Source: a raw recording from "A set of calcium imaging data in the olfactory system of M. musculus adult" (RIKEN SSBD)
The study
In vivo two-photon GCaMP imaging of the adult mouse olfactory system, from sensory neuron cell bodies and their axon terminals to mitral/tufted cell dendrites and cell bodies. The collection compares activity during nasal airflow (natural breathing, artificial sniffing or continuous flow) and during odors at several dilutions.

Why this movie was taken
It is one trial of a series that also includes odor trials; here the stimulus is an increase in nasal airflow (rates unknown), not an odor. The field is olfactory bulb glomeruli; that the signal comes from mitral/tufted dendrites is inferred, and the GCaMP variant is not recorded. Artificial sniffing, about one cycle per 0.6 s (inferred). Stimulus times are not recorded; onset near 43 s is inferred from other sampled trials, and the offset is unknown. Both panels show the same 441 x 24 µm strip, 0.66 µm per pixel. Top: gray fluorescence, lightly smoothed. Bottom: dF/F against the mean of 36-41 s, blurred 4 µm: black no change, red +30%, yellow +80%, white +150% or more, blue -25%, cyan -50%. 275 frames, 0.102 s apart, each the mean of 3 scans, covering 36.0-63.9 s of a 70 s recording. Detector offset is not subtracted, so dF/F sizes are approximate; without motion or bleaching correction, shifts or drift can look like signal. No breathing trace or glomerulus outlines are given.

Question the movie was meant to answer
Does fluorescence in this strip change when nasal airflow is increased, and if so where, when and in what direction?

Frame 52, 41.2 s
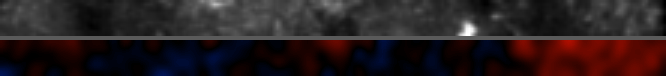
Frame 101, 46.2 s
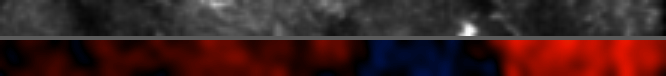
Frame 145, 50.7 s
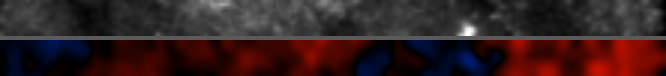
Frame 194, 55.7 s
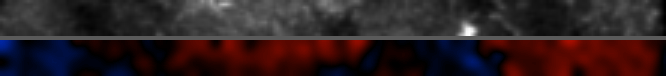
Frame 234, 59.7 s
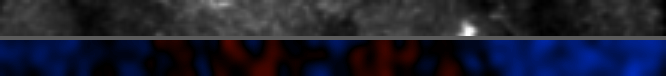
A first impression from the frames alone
A flow-type rise is excluded from one glomerulus-sized band with sharp, slanted borders. At about 44.0 s the far end jumps to 40-48% at sniff peaks and the opposite end and middle rise 15-25%. The band between them stays 0-5% below baseline, with slanted edges seen again at 44.8, 45.5, 47.1 and 49.5 s. The band is not silent, since it pulses weakly at the sniff rate. A flow-insensitive receptor input is one inference; excitation cancelled by interglomerular inhibition is another. Sparing of one strip segment argues against an illumination change or simple whole-field motion.

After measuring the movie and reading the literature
One glomerulus-sized band ignores an airflow increase
In one trial, when air flow through a mouse's nose was increased, most of a thin strip of the smell-processing brain area brightened, but one band about 80-110 µm wide did not; that band follows most artificial sniffs about 0.2 s later than the strongly excited end of the strip, and it appears to brighten, late, to an odor.

First, the limits. There is one flow trial, from one animal, with no flow log, no sensory-terminal image and no block of inhibition. Cause therefore stays untested, and a trace odor in the added air cannot be excluded.

A glomerulus gathers the input of one receptor type, so a flow response that stops at a sharp line is what a glomerular border should produce. The first reader saw such a gap, and it is real. When flow rose near 43.9 s the right end brightened by 32% and regions to the left by 13-25%, while the band changed by -1.3%, within its own baseline wander. It exceeded baseline in 0 of 19 sniffs, against 17 of 19 for the right end; a 2% step would have been detected. The reader's 'below baseline' values exist, but the band was already drifting down. Five of 19 sniffs fall below -2 SD, so a small dip is neither shown nor excluded.

The band is not a weak copy of its surroundings. It lagged the right end by 60-180° in 64 of 74 sniffs across two movies, about 0.2 s on average; ten sniffs did not fit, three of them among the seven after flow. Its sniff amplitude stayed near 2% during flow while the right end's grew from 6.7 to 10.5%. A late-phase mask made from pre-flow frames overlaps the spared area with Jaccard 0.95, and masks from the odor movie with 0.90-0.91, against 0.76 for the best shifted mask. Image shifts stayed under 0.5 µm, and blur or averaging would soften such edges, not create the gap. The lag is graded across the band during flow, perhaps from spill-over or two subunits.

In benzaldehyde the band rose in 17 of 20 sniffs, starting about 1.4 s after the odor-excited regions. Its image structure also changed then, so the size of this rise is uncertain; its return while the structure stayed changed argues that part is real.

The simplest account is a late-phase glomerulus with little net gain for flow. 'Flow-insensitive receptor input' is too strong, since a sniff-linked drive reaches it without odor. Cancellation by inhibition remains possible: the band and right end vary oppositely during stimulation (-0.51, -0.79), yet together before flow (+0.75), and no onset dip is significant.

The likely source paper was not read; a later paper says more flow raises amplitude in several glomeruli without affecting phase. In rats, 33 of 45 mitral cells ignored airflow. Selective flow sensitivity is known. This movie adds one example in which flow border and phase border coincide.

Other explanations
1) Flow-driven excitation cancelled by inhibition from excited neighbors: about 30%; cause untested. For: late phase; sniff-mean correlation with the right end -0.51 during flow and -0.79 during odor; 5 of 19 flow sniffs below -2 SD; a 4.6% rise after flow ends. Against: no significant onset dip, unchanged sniff amplitude, pre-stimulus correlation +0.75 in the flow trial (-0.27 in the other); slow drift can also produce the negative correlations, and the post-flow rise coincides with changed image structure.
2) Dead, saturated or non-reporting tissue: under 3%; it follows sniffs in both movies.
3) Motion, focus, illumination, projection or averaging: about 3% for the onset pattern. The 4 µm blur and 3-scan mean smooth edges and can lower sniff amplitude but cannot make a 100 µm gap; shared blur could help two masks agree, though masks from different frames and another movie agree too. Drift is a serious rival for the band rise after 57 s and for part of its odor rise.
4) Spill-over from neighbors as the band's signal: under 5%; phase differs by about 115°. It may cause the graded lag and could hide a larger dip.
5) Trace odor in the extra air: about 10%, not excluded without logs; the pattern is not that of benzaldehyde (right end +32% against -16%). It concerns the stimulus, so it can coexist with the others.

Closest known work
Nearest opened: PMC3027679, rat mitral/tufted units with deodorized airflow off to on, 33 of 45 air-insensitive and 12 air-sensitive. Same: selective flow sensitivity in bulb output. Differs: single units, rat, no map or borders. Left as new: one example in which the edge of flow sparing coincides with the edge of a late sniff-phase domain. PMC12506969 (opened): summarizes Iwata 2017, flow changes amplitude not phase; differs: behavior and inhibitory network, no spared glomerulus in passages read. PMC6597857 (opened): artificial inhalation, 9.5% of superficial tufted and 0 of 89 mitral cells responded to clean air, some suppressed; differs: cell bodies, no flow step. PMC6367436 (opened): early- and late-phase cells differ in lateral inhibition; differs: optogenetic, no airflow. PMC7378796 (opened): sniff-locking with calcium imaging; no flow step in passages read. PMC6596515 (Wu 2017, airflow-evoked patterns): could not be opened and may be closer.

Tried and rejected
True suppression of the band at flow onset: within null, though 5 of 19 sniffs fall below -2 SD. Motion as source of band modulation: at most 8.5% of variance. Post-flow rise as an off-response: confounded by changed image structure. Benzaldehyde rise as a clean positive control: weakened by structure change. One perfectly uniform phase domain: weakened by graded lag and the k-means split. Absolute phase at flow onset: depends on fitted frequency, so only phase relative to the right end is used. First script failed on a library argument. The '0.22 µm' label printed in a check is wrong; scale is 0.66 µm per pixel.

